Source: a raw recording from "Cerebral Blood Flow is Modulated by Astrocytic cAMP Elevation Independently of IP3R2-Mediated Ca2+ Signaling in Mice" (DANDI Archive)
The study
The authors ask whether a rise in cAMP in astrocytes, the cells that wrap the brain's blood vessels, changes vessel diameter in mouse cortex, and whether this needs calcium release through IP3 receptor type 2 (IP3R2). They use a light-driven cAMP-making enzyme (bPAC) in astrocytes, with IP3R2 knockouts, startle and whisker stimulation as comparisons.

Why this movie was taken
It is one of several startle-session recordings from IP3R2 knockout and wild-type mice, made to compare astrocyte calcium with and without the receptor. This is a female knockout, 14 weeks; the same animal has a separate bPAC blue-light recording. Somatosensory cortex is seen from above with a one-photon macroscope. Left: red astrocytic calcium indicator, brighter when calcium rises; vessels are dark, single cells unresolved. Right: smoothed change from the first 30 s, mid-grey none, white brighter, black dimmer, range ±5%, slow trend per pixel removed. Raw rate 5 Hz, 10 frames averaged, so about 2 s per frame, 0 to 370 s. Startle times are not stored, and whether the mouse was awake is not stated. Motion is uncorrected; blood volume, movement and bleaching also alter brightness. No scale. The recording was not chosen for its content and may be uneventful.

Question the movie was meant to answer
In a mouse lacking IP3R2, does the astrocyte calcium signal change during a startle session, and if so, when, where and in which direction?

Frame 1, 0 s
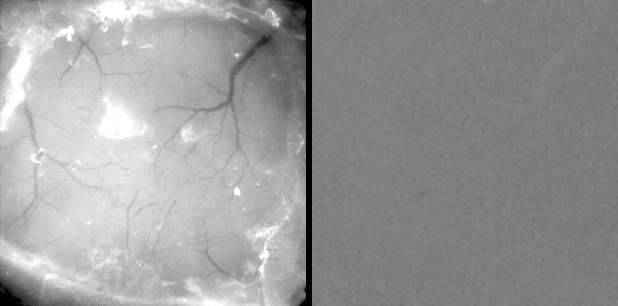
Astrocytes fill this patch of somatosensory cortex, their fine processes around synapses and their endfeet wrapped around vessels. The calcium indicator reports them as one diffuse glow, pooled over many cells and probably weighted toward superficial cortex. Branching surface vessels cross it as dark trees, because haemoglobin absorbs light and the vessel lumen holds no indicator.

In wild-type mice, other work shows that startle drives locus coeruleus neurons to release noradrenaline across cortex. Astrocytic alpha-1 receptors then act through Gq and phospholipase C to make IP3, which opens IP3R2 on the endoplasmic reticulum and raises calcium broadly within seconds. This mouse lacks IP3R2, so the session tests what remains: calcium entering across the plasma membrane or released by other routes could persist, while a dilating vessel bed could dim the signal without any fall in calcium.

For now the astrocytes are at baseline: the change map is nearly uniform, with no region or vessel territory standing out, though this frame belongs to its own reference period. The intense patch in mid-cortex and the smaller one beside the large vessel's branches probably mark dense indicator expression or autofluorescent tissue; absolute brightness cannot distinguish these from high resting calcium.

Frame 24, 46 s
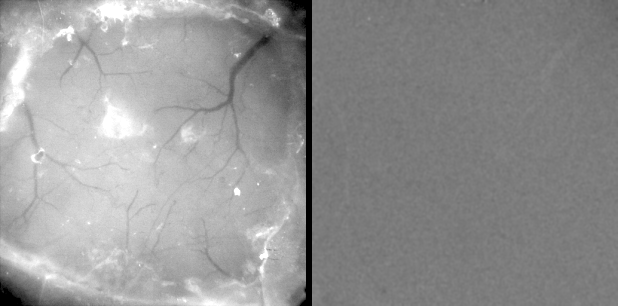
The astrocytes stay close to baseline through the first 46 s. The change map shows no rise spreading across the cortex and no vessel territory brightening, so any pooled calcium change is well under the few percent this display would reveal. Startle times are unknown, so this quiet could mean either that no startle has occurred yet or that one failed to raise calcium without IP3R2. Small, brief calcium events in single processes would also be averaged away here.

The one local departure is a weak dimming at the window's edge, beside the root of the large vessel, visible at 38 s and weaker by 46 s. A faint lighter streak now follows that vessel's trunk, but a similar trace was already there at 0 s. Astrocytes lowering their calcium only at this margin seems unlikely; a slight tissue shift, or a little more absorbing blood near the large vessel, is more plausible. The vessel shows no clear change in calibre to settle it.

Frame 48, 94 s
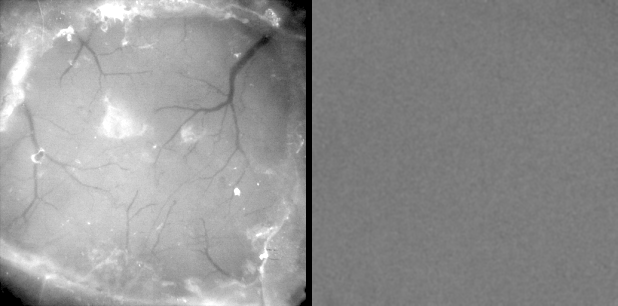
The astrocytes show no calcium rise up to 94 s; instead their pooled signal sags slightly. It averages about 0.3% below baseline from 50 s, with repeated lows near half a percent at 72, 76, 86 and 92 s, so the low at 86 s is one of several and not an isolated event. No patch or vessel territory separates from its surroundings, and the sag is close to even across the cortex.

Its direction is opposite to the noradrenaline-driven rise known from wild-type mice. A slow increase in absorbing blood, a drift in illumination or bleaching that the fitted trend did not fully remove could each cause it. A small fall in resting calcium across the network cannot be excluded, but nothing here favours it. The large vessel shows no measurable widening that would support blood.

The dimming at the window's edge beside that vessel has eased but not gone, while the lighter streak along the trunk has nearly faded. Both fit a small local shift of tissue or fluid better than a sustained calcium change in endfeet. Without startle times, this quiet still cannot be credited to the loss of IP3R2.

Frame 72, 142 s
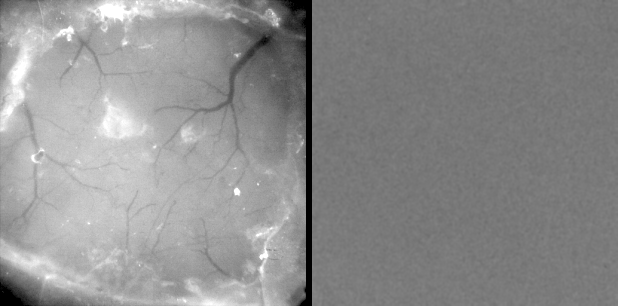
The pooled astrocyte signal lifts a little after 98 s, ending the low spell of the previous minute. It averages about 0.3% above its level at 96 to 100 s from 102 to 110 s, which only brings it back to the starting baseline, then settles about 0.3% low again from 126 to 142 s. The lift has no origin and no spreading front.

On its own it would pass for flicker, but the timing matters. Sessions from two other knockouts and two wild-type mice also step up at 98 s, so the lift here may belong to an event scheduled at the same point in every session, possibly a startle. If so, it does not need IP3R2. Movement, less absorbing blood or weak calcium entry by other routes could each produce a change this small.

At 134 s a thin dimming traces the vessel along the left side of the window, with a fainter trace near the upper-left vessel; it is gone by 142 s. Its confinement to vessels points to slightly more absorbing blood or a small tissue shift, not a calcium fall across the astrocyte network. Neither vessel widens measurably, so dilation remains a guess.

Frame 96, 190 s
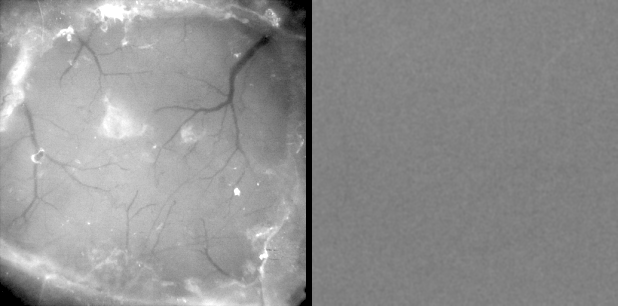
The pooled astrocyte signal jumps at 158 s. Until 156 s it sits about a quarter of a percent below baseline; within one 2 s step it rises by about three quarters of a percent, stays raised on average by about 0.3% to 188 s with a peak near 0.6% at 174 s, and is back near baseline by 190 s. The jump comes about 60 s after the small lift near 98 s, and sessions from other knockout and wild-type mice also tend to brighten at this moment, so it probably follows a scheduled stimulus, most likely a startle.

The cortex rises almost everywhere at once, while the rim at its lower-left edge rises only about half as much. That makes a lamp flicker less likely and favours a change in the tissue. Astrocyte calcium entering through IP3R2-independent routes could contribute to the half-minute plateau. The first step, complete within 2 s and tiny beside startle calcium seen in single wild-type cells (PMC6981284), could equally be a twitch or a brief fall in absorbing blood.

Faint vessel traces come and go: darker along the upper-left vessel and the large vessel's branches at 150 s, lighter along the large vessel's trunk at 154, 158 and 190 s. No vessel changes calibre measurably, so blood content, tissue position and endfoot calcium cannot be separated.

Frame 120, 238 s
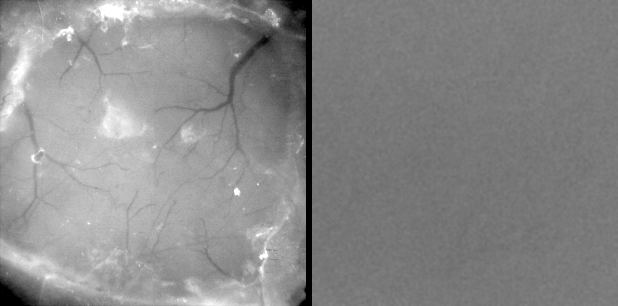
The pooled astrocyte signal jumps again at 218 s, by about three quarters of a percent in one 2 s step, 60 s after the previous jump. It reaches about 0.6% above baseline, falls by more than half in the next 2 s, averages about 0.1% above baseline to 236 s and then sinks. Recurrence on a one-minute schedule makes chance flicker unlikely. The other knockout sessions and both wild-type sessions also step up at 218 s, so the change is probably tied to the startles and does not require IP3R2.

The brief peak is too short-lived to look like store-released calcium spreading through an astrocyte network; movement or a short fall in absorbing blood suits it better. The cortex rises about twice as much as the lower-left rim, so a lamp change alone does not explain it. The weaker tail could hold some calcium from plasma-membrane entry, but nothing here identifies it.

Earlier, at 200 s, the left vessel and the upper-left vessel turn faintly darker for a moment. At 238 s the middle and lower cortex dims by about 0.4%, less along the upper margin, with a darker trace along a fine vessel there. More absorbing blood would fit both, but no vessel widens measurably and a calcium fall remains possible.

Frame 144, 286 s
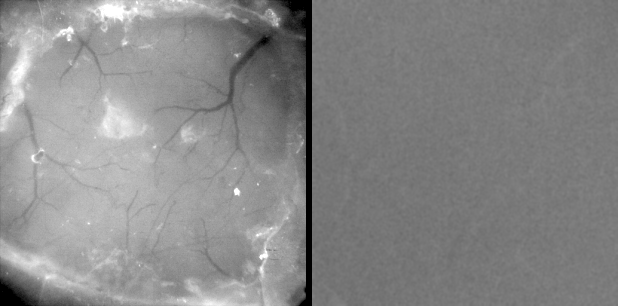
The pooled astrocyte signal stays about 0.2% below baseline after 238 s, then steps up by roughly half a percent between 276 and 278 s, 60 s after the jump at 218 s. The step only brings it just above baseline and it is low again by 286 s, so this is the weakest and shortest of the last three. The other sessions, knockout and wild-type, also rise at 278 s, which again points to a scheduled stimulus, probably the startle, and not to random flicker. Its brevity and lack of a spreading front give no sign of a sustained network-wide calcium response.

The large vessel's trunk carries faint traces that change sign: lighter at 246 s, darker at 274 s, lighter at 278 s, darker at 280 s and lighter again at 286 s. The reversal within 2 s of the step fits movement of the tissue or a quick change in absorbing blood. Endfoot calcium could contribute, but it would not be expected to flip this fast, and no narrowing or widening is measurable to support a vascular cause.

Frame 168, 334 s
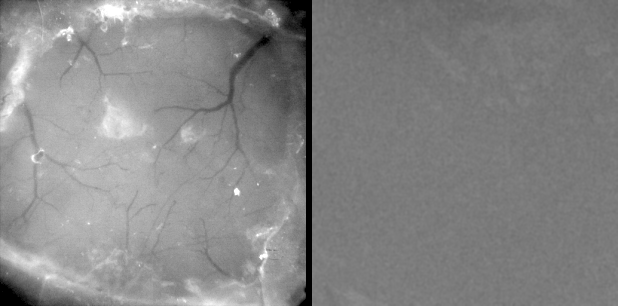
The astrocytes show no network-wide calcium rise, but the upper cortex now behaves differently from the rest. After a dimming along the upper margin at 292 s, a faint, mottled brightening, well under 1%, appears by 294 s between the upper-left vessel and the large vessel's territory and is still there at 334 s. It holds exactly the same pattern while the rest of the field stays about 0.3% below baseline, sinking to about half a percent below at 320 to 330 s, so it outlasts any flicker.

A local calcium rise through IP3R2-independent routes could do this. However, the brightening is streaky, starts abruptly, does not spread, and comes with dimming along the adjacent upper margin and a lighter line on the opposite, lower-left rim, where an astrocyte response is least expected. That pairing of opposite changes at edges fits a small physical change better, such as a tilt or depth shift or fluid moving under the window, perhaps when the animal moved. The vessels do not slide sideways by a measurable amount, so a plain lateral shift is less likely. Less absorbing blood locally is also possible, though no vessel clearly narrows. Without startle times, a link to arousal is only a guess.

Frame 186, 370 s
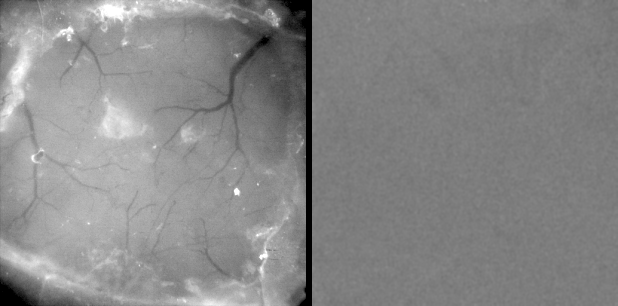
The pooled astrocyte signal jumps once more at 338 s, by about 0.7% in one 2 s step, 60 s after the step at 278 s, and stays near baseline afterwards instead of about 0.35% below it. The mottled brightening in upper cortex is still present at 338 s and vanishes abruptly by 340 s, when its streaks turn faintly darker than their surroundings and stay so to 370 s. At 340 and 342 s the large vessel's trunk turns darker, then lighter at 360 and 364 s. One short length of trunk measures about 3% narrower from 340 s, but the length upstream does not, so this is not clear constriction. A sudden tissue change at the moment of the jump fits the animal moving, probably at a startle, better than local calcium release.

Over 370 s, then, this knockout shows no calcium event above 1%, but it does show small, abrupt rises at one-minute intervals. Sessions from two wild-type mice show rises at the same times and of similar size. This readout therefore gives no sign that the knockout lost a response the wild-types have, and it cannot say how much of the rise is calcium, blood or movement. Brief events in single processes, or slow changes removed with the trend, could also be missed.

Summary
Astrocytes contact synapses and wrap vessels with endfeet. In wild-type mice, other work shows that startle releases noradrenaline, which acts through alpha-1 receptors, Gq and IP3 to raise astrocytic calcium (PMC6981284). Without IP3R2, small, isolated events persist and can still follow behaviour (PMC12293227).

The pooled astrocyte signal never moved more than about 0.6% from baseline, but it was not random. It stepped up by half to three quarters of a percent, within 2 s, at 158, 218, 278 and 338 s, after a smaller lift at 98–102 s. The rise lasted about 30 s after 158 s and only seconds after 278 s. It appeared across the cortex at once, about half as strongly in the lower-left rim, and had no spreading front. A mottled brightening held in upper cortex from 294 to 338 s and reversed by 340 s. Faint traces along the large vessel changed sign without clear calibre change. Raw fluorescence fell slowly, probably through bleaching, but the change map removes such trends.

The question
The movie answers partly. The signal does change: it rises briefly and slightly, over the whole cortex, at 60 s intervals (clearest at 158, 218 and 338 s). Startle times are not stored, but two other knockouts and two wild-type mice show rises at the same times, so startles are the likely cause. Averaged over 12 s the rise is about 0.3% in all five sessions, with no sign of a larger response in wild-types. Two wild-types of different age and sex are not a matched control, so this neither shows nor refutes a need for IP3R2. Calcium, blood absorption and movement cannot be separated here. The same animal's signal rose by about 3.5% just after blue light in its bPAC recording, so changes of a few percent would have been seen. Brief events in single processes, or slow changes removed with the trend, could have escaped detection.

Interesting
1. A rise of well under 1% recurs every 60 s in knockouts and wild-types alike. I am confident of the timing, fairly confident that it follows the startles, and unsure of the cause. Movement and less absorbing blood are the leading explanations for the first 2 s; calcium from IP3R2-independent routes could add to the plateau. Stored startle times, a calcium-insensitive reference fluorophore and haemoglobin reflectance would separate these.

2. The large vessel's trunk carries faint lighter traces (42, 190, 286, 360 s) and darker ones (274, 280, 340 s), two of the darker ones just after a one-minute step. These could reflect vessel tone, blood content or tissue shift; endfoot calcium is less likely. Confidence is low. Motion-corrected diameter measurements, then two-photon endfoot imaging, would test this.

3. Upper cortex brightens at 294–338 s and flips to slightly darker by 340 s, just after a one-minute step. Movement, tilt or fluid under the window is likeliest, since the change is abrupt and has opposite signs at the window's edges. Confidence in a calcium cause is very low. Recording face, pupil and locomotion would show whether it follows movement.

